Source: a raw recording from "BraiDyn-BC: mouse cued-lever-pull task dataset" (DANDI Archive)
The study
Head-fixed mice expressing the calcium indicator GCaMP6s in excitatory neurons are imaged across the dorsal cortex through the intact skull while learning, over 15 sessions, to pull a lever after a tone for water. They are also imaged at rest and, after training, under anaesthesia with sensory stimulation.

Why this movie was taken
It is one of many recordings, an awake resting-state session before the first training day; nobody chose it for what it shows. Male mouse VG1-GC#105 (VGluT1-Cre::Ai162, 124 days old); lever free, no tones or rewards. Olfactory bulbs at top, visual cortex at bottom, left hemisphere on the left. Left panel: blue-excited fluorescence, fixed contrast. Right panel: blue minus violet dF/F against each pixel's 25th percentile in the clip, -8.4% (black) to +26.9% (white); brighter means more active. Some blood-flow signal may remain on vessels. The signal is population activity, not single cells. The 199 frames cover 0 to 59.4 s of a longer recording, about 0.3 s apart, each averaging 9 raw frames, so faster events are blurred. Motion-corrected by the authors; no bleaching correction by us. No scale recorded. Sensors detected no lever pulls or licks; body movement (1 = session average) was mostly 0.2 to 0.5, reaching 1.0 at 14-16 s and 1.6-1.7 at 42-46 s.

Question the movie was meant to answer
How does activity across the dorsal cortex vary in an awake, untrained mouse at rest, and does it relate to body movement?

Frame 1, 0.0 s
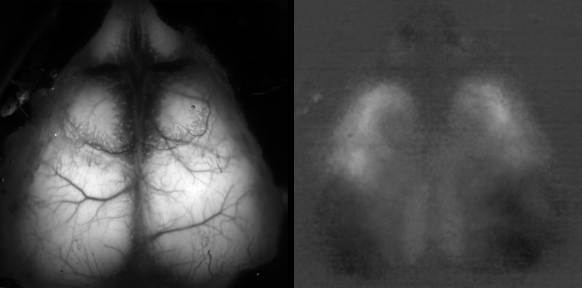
The dorsal cortex of an awake, untrained mouse is being filmed through intact skull: frontal motor areas lie behind the olfactory bulbs, somatosensory areas behind and lateral to them, retrosplenial cortex along the midline and visual cortex at the back. VGluT1-expressing excitatory neurons carry GCaMP6s, which brightens as spiking lets calcium in. Each pixel pools many cell bodies, dendrites and axons, and the indicator's slow decay outlasts the spikes. Known from other work, thalamic input, long-range connections through the callosum and arousal-linked neuromodulators keep these areas fluctuating together even without a task. The recording asks how that spontaneous activity varies, and whether it follows body movement.

At this moment the two hemispheres share an uneven state. Activity is raised along an arc from anterolateral frontal cortex into lateral, probably orofacial, somatosensory cortex, with a stronger posterior end on the left. Posterolateral cortex, including lateral visual areas, is near or below its baseline, lowest on the right, while retrosplenial cortex is only slightly raised. The mirrored pattern fits linked sensorimotor networks, perhaps engaged by small face or whisker movements, although no licking was detected. One frame cannot show whether this activity is rising or fading.

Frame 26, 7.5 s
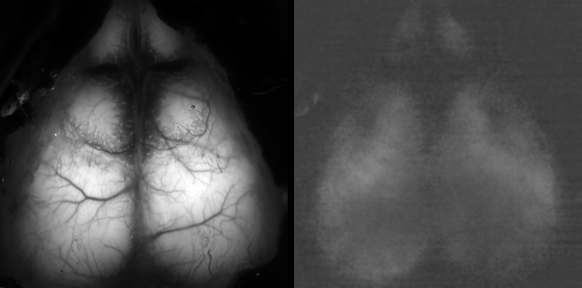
The resting cortex moves through several network states in a few seconds, mostly mirrored across the hemispheres, while body movement stays low. The opening frontal-lateral arc gives way within about 1.2 s to paired activity in medial frontal and posterolateral cortex, probably whisker somatosensory or neighbouring areas, at first stronger on the right and balanced by 1.5 s. A similar arc returns by 2.4 s, so it looks like a recurring configuration. At 3.6 s most of the cortex is active, with an asymmetric focus in right, probably limb, somatosensory cortex.

Most areas fall below baseline at 4.2 s, rebound through the arc at 4.5 s and bilateral limb somatosensory patches at 4.8 s, then fall again by 5.1 s, while the olfactory bulbs stay raised and vary separately. Visual cortex then bursts at 6.6 s, about twice as strongly on the left as on the right, so drive shared by the hemispheres cannot explain every state. Activity is now moderate and diffuse, with an oblique frontal-to-lateral somatosensory band on each side. Callosal and shared thalamic or neuromodulatory input could explain the usual symmetry; gross movement alone does not readily explain these shifts, but unmeasured whisking could.

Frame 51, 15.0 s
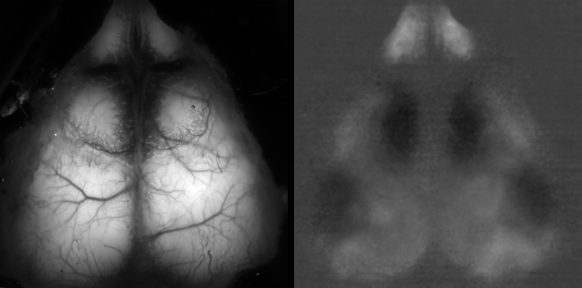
The resting cortex first replays two earlier configurations, then enters a movement-linked state in which posterior areas surge as frontal cortex falls. At 8.7 s medial frontal cortex and the posterolateral whisker or auditory areas are active together on both sides. By 9.9 s the frontal-lateral arc replaces them, and this recurrence supports coupled networks rather than independent local fluctuations. Posterior and parietal activity falls by 11.4 s, then visual cortex recovers alongside the arc at 12.6 s.

Both olfactory bulbs rise from about 13 s, as movement starts to increase (0.5 at 12-14 s, 1.0 at 14-16 s), and most of the cortex drops at 13.5-13.8 s. At 14.1-14.4 s limb somatosensory, parietal, retrosplenial and visual cortex surge by about 9-14% on both sides, fitting movement feedback plus arousal. Anterolateral frontal cortex meanwhile falls, to at least 8% below baseline by 14.7 s. At 15.0 s medial frontal and posterolateral areas are below baseline while parietal and visual cortex stay moderately raised and the bulbs high. Faster sniffing probably drives mitral and tufted cells, whose firing it changes even without added odour (PMC6306510). One bout cannot show cause.

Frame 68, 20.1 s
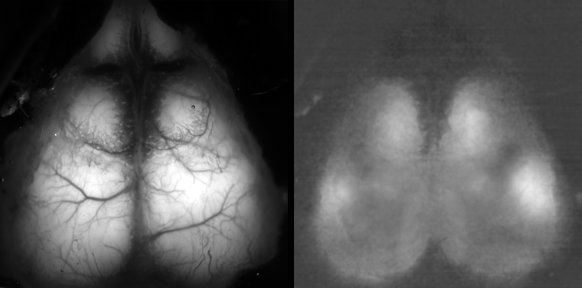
The resting cortex drops into its deepest trough so far, then rebounds in steps into the medial frontal and posterolateral configuration seen earlier. At 15.9 s, as the movement bout ends, frontal and lateral somatosensory cortex fall far below baseline on both sides, while parietal and retrosplenial cortex stay near it and the bulbs remain raised. The frontal-lateral arc is back by 16.5 s, but somatosensory cortex dips again at 17.4 s. A drop and recovery within about a second is faster than most blood-volume changes, so synchronous withdrawal of excitatory drive, with calcium clearing between bursts, is the likelier main cause. About half of the somatosensory depth near 16 s appears only after blood-flow correction, however, so the size of the fall is uncertain.

The bulbs fade to below baseline by 18.3 s, fitting a subsiding sniffing or arousal episode. Medial frontal and posterolateral activity appears at 18.9 s, strongly biased to the right posterolaterally (about 19% against 11%), dips at 19.2-19.5 s, and is strongest at 20.1 s, with most of the cortex raised. Because movement is low again, this could be a post-arousal rebound or simply another spontaneous cycle.

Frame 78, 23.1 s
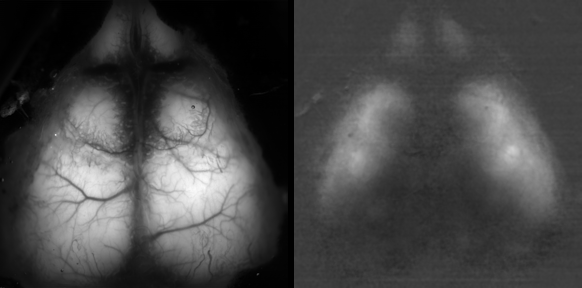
The resting cortex swings between two nearly opposite network states while body movement stays low. Medial frontal and posterolateral areas weaken at 20.4 s, then strengthen to a new peak at 21.0 s. By 21.3-21.6 s the posterolateral activity extends into an oblique band through parietal-somatosensory cortex, while anterolateral frontal and neighbouring lateral somatosensory cortex drop below baseline on both sides. That silenced zone is much of the arc's own territory, so the two networks may compete, or a shared input may alternate between them.

The arc then takes over: activity is diffuse at 22.2 s, concentrates frontally and laterally by 22.5 s, and by 23.1 s the midline and posterior cortex are low. Such opposed, second-scale shifts do not fit a uniform brightness or blood change. A small focus in right, probably limb, somatosensory cortex has a weaker left counterpart. The bulbs now rise with the arc, perhaps through sniffing and orofacial movement; at 15.9 s they were high while the arc's territory was low, so this pairing is not fixed.

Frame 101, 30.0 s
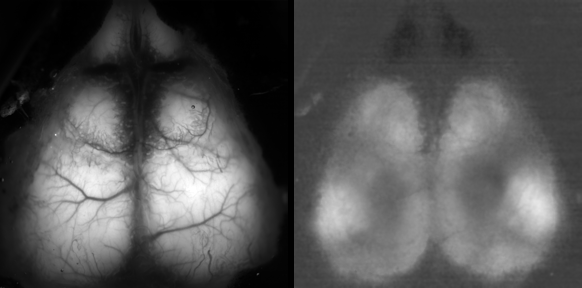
The resting cortex repeats, without a recorded movement bout, a weaker version of the sequence seen around 14-20 s. The bulbs rise at 23.7 s, the arc's frontal part drops below baseline at 24.0 s and partly returns at 24.3 s. At 25.2 s retrosplenial, parietal and visual cortex rise by about 5%, less than half the surge at 14.4 s. Medial frontal and posterolateral cortex fall together, to 5-7% below baseline by 25.8 s, sparing small far posterolateral, probably auditory or lateral visual, foci. By 26.4 s most areas recover, but a second trough takes in nearly the whole cortex at 27.0 s. The arc returns at 27.6 s, then activity widens through frontal and lateral cortex by 28.8 s.

Now medial frontal and posterolateral areas are strongly active, with the parietal-somatosensory cortex between them lower and the bulbs below baseline. Because this pair falls and rises together, it probably forms one coupled network, perhaps whisker motor and sensory cortex; whisker sensory cortex innervates such a frontal region in mice (PMC5798595). The repeat shows that a movement bout is not required for this sequence, though movement may strengthen it; a sniffing, whisking or arousal cycle remains possible but unmeasured.

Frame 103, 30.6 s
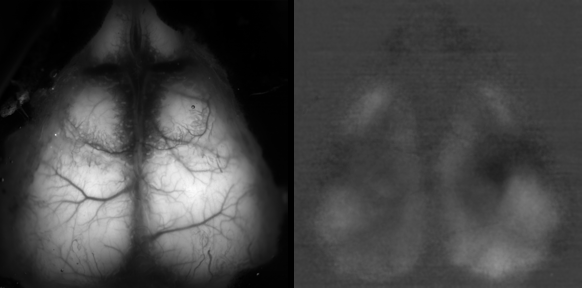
The coupled medial frontal and posterolateral network switches off within about half a second while body movement stays low. Medial frontal cortex falls from about 15% to 2%, and the posterolateral areas from about 20% to 4% on the left and 7% on the right, with the steepest loss on both by 30.3 s. A drop this fast, given GCaMP6s's slow decay, suggests that excitatory spiking fell abruptly across much of the cortex. The areas fall in the same 0.3 s step, which supports one coupled network, but a posterolateral residue lasts longer, especially on the right.

Right visual cortex holds its activity as left visual cortex sinks towards baseline, while right somatosensory cortex dips below baseline just anteromedial to the active posterolateral area. This one-sided pattern weakens a purely global arousal or blood-flow explanation; local recurrent activity or unequal thalamic input could produce it. Narrow anterolateral frontal strips persist on both sides, but lateral somatosensory cortex has not joined them, so the full arc has not returned. The bulbs recover to nearly baseline.

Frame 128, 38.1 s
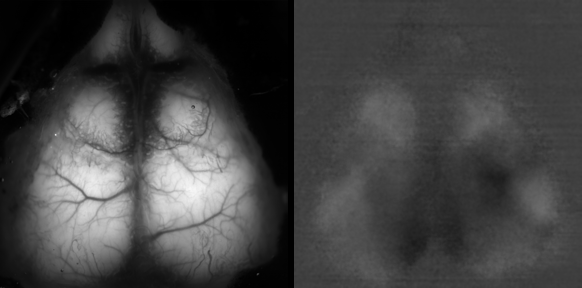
The resting cortex runs through the trough-and-rebound sequence a third time, again outside the recorded movement bouts. The posterolateral areas already re-fire at 30.9 s, more strongly on the right, while the arc's territory is low; after a dip at 31.5 s they recover with medial frontal cortex by 32.1 s. Activity is broad by 33.0 s as both olfactory bulbs rise. By 34.2 s the bulbs are higher still while nearly the whole cortex falls, deepest in frontal and lateral somatosensory areas. The arc returns by 34.8-35.1 s as the bulbs subside, most of the cortex is active at 36.0-36.3 s, then posterolateral areas surge on both sides with medial frontal cortex at 36.9 s.

Bulb rises have now accompanied troughs three times, roughly 9-10 s apart, so a recurrent sniffing or arousal episode is a stronger candidate than gross movement. Breathing and arousal were not measured.

By 38.1 s the paired network is fading, with right posterolateral activity persisting more focally. Retrosplenial cortex has been below baseline since 37.5 s, so posterior midline areas lose drive while frontal cortex stays modestly active.

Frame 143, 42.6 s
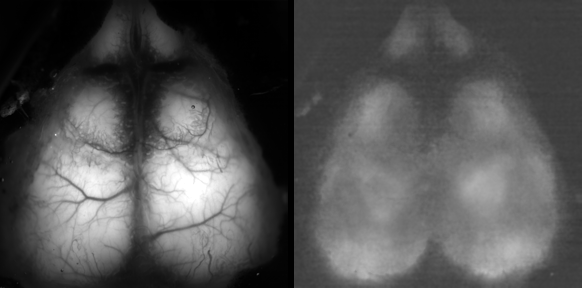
The resting cortex enters a nearly global active state as the largest recorded body-movement bout begins (42-46 s). The frontal-lateral arc returns at 38.4 s, with raised bulbs by 39.0 s. Posterior midline and visual areas are low at 39.6 s, and activity is broad again by 40.2 s. Nearly the whole cortex drops at 40.8 s; by 41.1 s the arc's territory and visual cortex remain low on both sides, sparing small medial frontal, left posterolateral and right parietal-somatosensory foci. The bulbs are near baseline in this trough, so the bulb-trough pairing I proposed is not consistent.

Recovery begins posteriorly at 41.4 s, strongest in left posterolateral cortex, while the frontal arc stays suppressed. Frontal, somatosensory and visual cortex then all rise by 42.6 s, with the bulbs, much as at the start of the 14-16 s bout. In other mouse studies, movement and arousal activate cortex broadly, probably through thalamic and neuromodulatory input. The strong right focus, probably limb or trunk somatosensory, could carry movement feedback, but it was already active at 41.1 s. One onset cannot establish cause, and blood flow may contribute.

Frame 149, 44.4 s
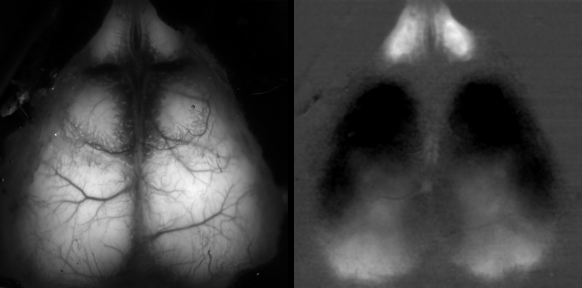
The largest movement bout splits the cortex into opposed anterior and posterior states, so the nearly global activation I described at 42.6 s was only brief. Limb or trunk somatosensory and neighbouring parietal areas surge on both sides by 42.9 s, more strongly on the right, and visual cortex peaks around 43.2-43.5 s, about 25% above baseline. This fits movement feedback plus arousal; in other mouse studies, movement raises visual cortical responsiveness even without new visual input. The olfactory bulbs also climb and stay high, near 20%, perhaps through faster sniffing.

Anterolateral frontal activity is already falling by 42.9 s. The loss then spreads into medial frontal and lateral somatosensory cortex, far below baseline by 44.4 s as the posterior areas fade. The frontal fall is also present before blood-flow correction, so excitatory drive has probably been withdrawn there, though movement-evoked blood-volume change could distort its size, and vessel outlines show that the correction is incomplete. The smaller bout produced nearly the same split at 14.4-14.7 s. A weaker version at 24.0-25.2 s had no bout, so movement may amplify a recurring state.

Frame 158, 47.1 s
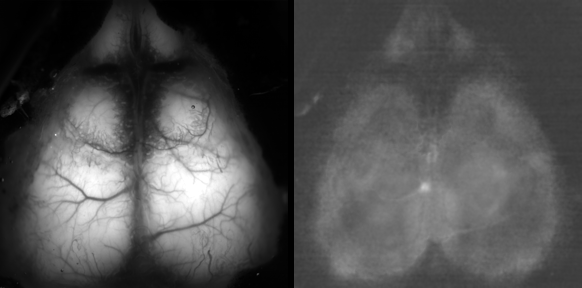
The cortex leaves the movement-linked state in stages as the bout ends near 46 s. First, visual, retrosplenial and parietal cortex surge together at 45.0 s while the frontal trough partly lifts, leaving paired lateral, probably orofacial, somatosensory foci suppressed; the bulbs peak at the same moment, about 23% above baseline. The frontal and lateral trough then deepens again by 45.6-45.9 s as posterior activity fades. This rapid relief and return also appears before blood-flow correction and favours fluctuating excitatory drive.

By 46.2 s anterolateral frontal cortex recovers, where the loss began. Somatosensory cortex still reads about 8% below baseline at 46.5 s, but only about 2% below before correction, so this lingering suppression may be mostly a blood-flow effect rather than silenced neurons. The arc's frontal part strengthens by 46.8 s and the bulbs return towards baseline, fitting a subsiding sniffing or arousal episode. At 47.1 s nearly the whole cortex is moderately active, with little regional contrast. Shared thalamic or neuromodulatory input could drive so uniform a rise; the midline focus where a vein meets the sinus is probably vascular.

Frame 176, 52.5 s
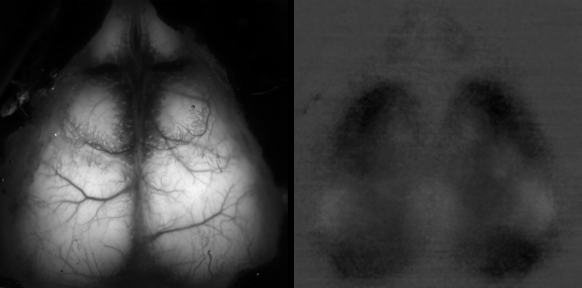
The resting cortex returns to its cycling network states after the movement bout, then enters a deep trough with body movement low. By 48.0 s the arc's frontal part is active together with parietal, retrosplenial and visual cortex, while small somatosensory foci near the limb-orofacial border are low. Activity concentrates in oblique parietal-somatosensory bands at 48.9 s, then shifts to medial frontal and posterolateral cortex, strongest at 50.4 s and fading by 50.7 s as the arc's territory falls. This pair is nearly balanced across hemispheres, so its earlier right bias is not fixed, and the bulbs are raised with it, unlike at 30.0 s.

The pair collapses by 51.6 s, leaving a left, probably trunk or hindlimb, somatosensory focus that had also stood out at 48.0 and 49.8 s, perhaps a locally recurrent circuit. Frontal, lateral and posterolateral cortex rebound briefly at 51.9-52.2 s. By 52.5 s the arc's territory and visual cortex are far below baseline, sparing posterolateral and retrosplenial areas. The 41.1 s trough had a broadly similar layout, so that drop need not have been movement preparation; excitatory drive probably falls in these areas spontaneously.

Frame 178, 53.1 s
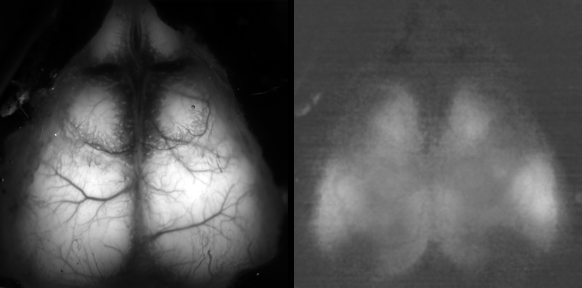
The resting cortex leaves its trough within about 0.6 s through the paired medial frontal and posterolateral network, with body movement still low. Medial frontal, posterolateral and retrosplenial cortex recover first at 52.8 s, while the arc's territory and lateral visual cortex remain suppressed. By 53.1 s the pair is strongly active, most of all posterolaterally on the right, and retrosplenial cortex is also high, near 11%. The arc's frontal territory has only just recovered to a few per cent above baseline, and the bulbs stay near theirs.

So fast a mirrored rise fits synchronous excitatory spiking, perhaps recruited by shared thalamic input and spread through cortico-cortical and callosal connections. Recovery begins partly in areas the trough spared, so these may have stayed more excitable. The troughs near 16, 27 and 34 s were followed by the arc before this pair surged; here the pair comes first, as posterior areas did after the 41.1 s trough, so the order of states is flexible.

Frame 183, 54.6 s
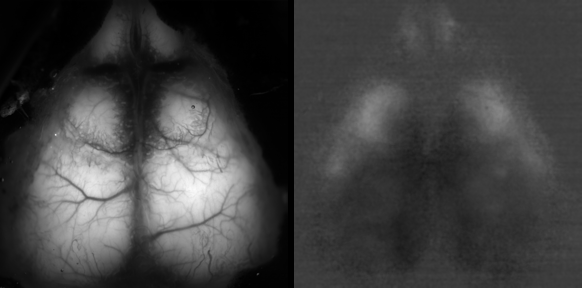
The resting cortex hands activity from the paired medial frontal and posterolateral network to the frontal-lateral arc within about a second, with body movement low. The pair weakens sharply by 53.4 s, leaving activity in parietal-somatosensory cortex, including the left trunk or hindlimb focus seen before. The arc emerges as this fades at 53.7 s and is strong on both sides by 54.0 s, with a small left lateral, probably orofacial, focus.

Visual cortex is near baseline at 53.7 s and rises modestly with posterior somatosensory cortex by 54.3 s; both then fall below baseline with the midline areas by 54.6 s, while the arc persists. Excitatory drive has probably dropped selectively there, since a global brightness change would have dimmed the arc similarly. The bulbs are only slightly raised, much as in the 23.1 s configuration. Sniffing with orofacial movement could link bulbs and arc, but neither was measured.

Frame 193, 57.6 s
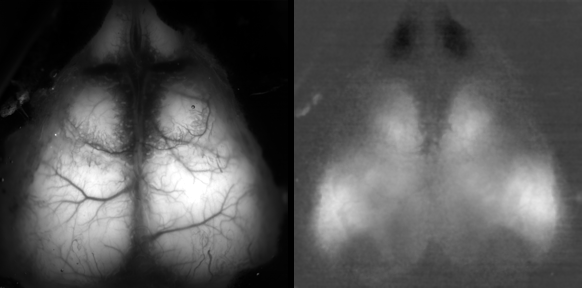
The resting cortex hands activity back from the frontal-lateral arc to the paired medial frontal and posterolateral network, with no movement bout recorded. The arc weakens by 55.2 s, returns strongly on both sides by 56.1 s, then collapses between 56.7 and 57.0 s. Left visual cortex stays far below baseline at 56.1 s while the right has largely recovered, so posterior drive returns unequally across the hemispheres.

As the arc fades, the left, probably trunk or hindlimb, somatosensory focus stands out at 57.0 s with a weaker right counterpart. It also appeared in the reverse handover at 53.4 s, so this region may help link the two networks, or simply outlast both. By 57.6 s the pair surges almost symmetrically, slightly stronger posterolaterally on the right, fitting shared or callosal excitation.

The bulbs fall throughout to well below baseline, even as the arc peaks, which weakens the sniffing link between bulbs and arc I suggested at 54.6 s.

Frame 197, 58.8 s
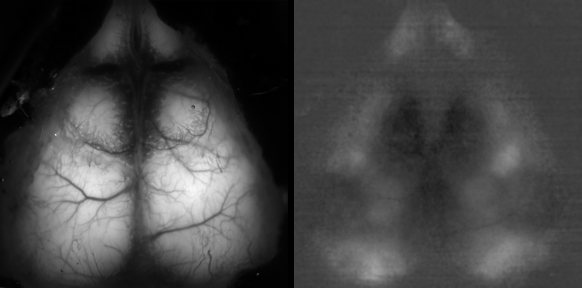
The resting cortex passes from the paired network through a brief, nearly uniform state into almost its reverse within 1.2 s, with no movement bout recorded. By 57.9 s the pair weakens as visual and retrosplenial cortex surge on both sides and parietal cortex stays high, while the arc's frontal territory sinks to about baseline. That territory recovers by 58.2 s, levelling activity across the cortex. This could be a wave of excitation or sequential thalamic recruitment, but 0.3 s sampling cannot separate them, and blood-flow correction contributes several per cent to this uniform level.

By 58.5 s medial frontal and midline cortex drop first, and by 58.8 s they are below baseline, with posterolateral areas near it. Paired somatosensory foci near the limb-orofacial border, at the site that stood out on the right at 3.6 s, and visual cortex keep firing above baseline, so excitatory drive has been withdrawn selectively rather than globally.

The bulbs climb from deep suppression to above baseline. A bulb rise thus precedes and accompanies this trough, as in several earlier ones, again allowing an unmeasured sniffing or arousal cycle.

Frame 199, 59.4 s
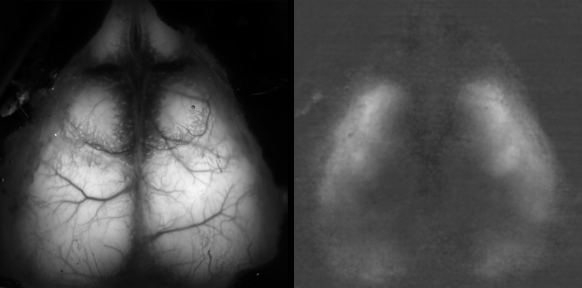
The resting cortex deepens its trough slightly, then rebounds within about 0.3 s through the frontal-lateral arc, with no movement bout recorded. At 59.1 s medial frontal and posterolateral areas are a few per cent below baseline on both sides and the lateral somatosensory foci weaken, while visual cortex stays active. By 59.4 s the arc is strong and mirrored, reaching further back on the right. The paired network's areas return to slightly above baseline, and visual activity subsides. The arc's territory had stayed faintly active through the trough, so rebound again begins in spared cortex, as at 53.1 s. The bulbs fall as the trough deepens, so here their rise leads the trough rather than tracking it.

Across this minute, similar states recur with and without movement, and average cortical activity does not follow movement (r = 0.14 in 2 s means). What follows it are the bulbs (r = 0.83) and the excess of parietal and visual over frontal activity (r = 0.79). Both depend largely on two bouts, so cause is not established, and whisking, sniffing and arousal remain unmeasured.

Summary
Excitatory neurons in the awake dorsal cortex fire in coordinated, mostly mirrored patterns, and GCaMP6s reports their pooled calcium. Callosal, thalamic and neuromodulatory connections probably supply this coordination; callosal input helps synchronise the two barrel cortices in quiet wakefulness (PMC8253780). Over the minute, the cortex moved among a few recurring states, often within a second. A frontal-lateral arc was active at 0.0, 23.1, 54.0 and 59.4 s. A paired medial frontal and posterolateral network, perhaps whisker motor and sensory cortex, was active at 20.1, 30.0, 53.1 and 57.6 s; its two parts rose and fell as one (r = 0.93). Symmetry sometimes broke, as in the left visual burst at 6.6 s.

Troughs occurred near 15.9, 25.8, 27.0, 34.2, 40.8, 44.4-45.9, 52.5 and 59.1 s, sparing different areas, and often gave way to one of the two networks. Excitatory drive was therefore probably withdrawn selectively, although blood-flow correction deepens the troughs near 16 and 46 s. In both movement bouts, brief broad activity at the start became a posterior surge (limb somatosensory, parietal, visual) with falling frontal activity and high olfactory bulbs: by 14.4 s in the smaller bout and by 43.2-44.4 s, more strongly, in the larger.

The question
Resting activity clearly varies as recurring, largely symmetric network states: compare the arc at 0.0, 23.1 and 59.4 s with the paired network at 53.1 s. Most transitions occurred with low body movement, so gross movement is not required for them.

Movement relates to where activity lies rather than how much there is. In 2 s means, average cortical activity hardly follows movement (r = 0.14), but the bulbs (r = 0.83) and the excess of parietal and visual over frontal activity (r = 0.79) do. Two bouts dominate these values and cannot establish cause. A weaker front-to-back split at 24.0-25.2 s had no bout. In two other resting mice of this dataset, bulbs also followed movement (r = 0.75 and 0.64), but average cortical activity rose too (r = 0.73 and 0.94), so the frontal fall may be particular to this mouse or clip. Whisking, sniffing, arousal and residual blood signal remain unresolved.

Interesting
1. The arc and paired network sometimes replaced one another (53.1-54.0 and 56.1-57.6 s). Overall they rise and fall together (r = 0.53); only outside the bouts, and after removing the shared cortical level, do they oppose each other (r = -0.41). A weak competition on top of common drive is possible. My confidence is moderate in the handovers and low in the mechanism; longer recordings and silencing medial frontal cortex could test it.

2. Olfactory bulb rises preceded falls in the paired network by about 0.3-0.6 s, even outside the bouts (r = -0.6), though not every time: the bulbs were near baseline at 41.1 s. Sniffing or arousal could link them. My confidence in the timing is moderate and in the cause low; simultaneous respiration and pupil recording, with a calcium-insensitive fluorophore control, would test this.

3. A left, probably trunk or hindlimb, somatosensory focus stood out at 48.0, 49.8 and 51.6 s and during handovers in both directions (53.4, 57.0 s). It could relay activity between networks or simply outlast them. My confidence in its recurrence is good and in a relay role low. Sensory mapping, faster imaging and focal silencing could distinguish these.

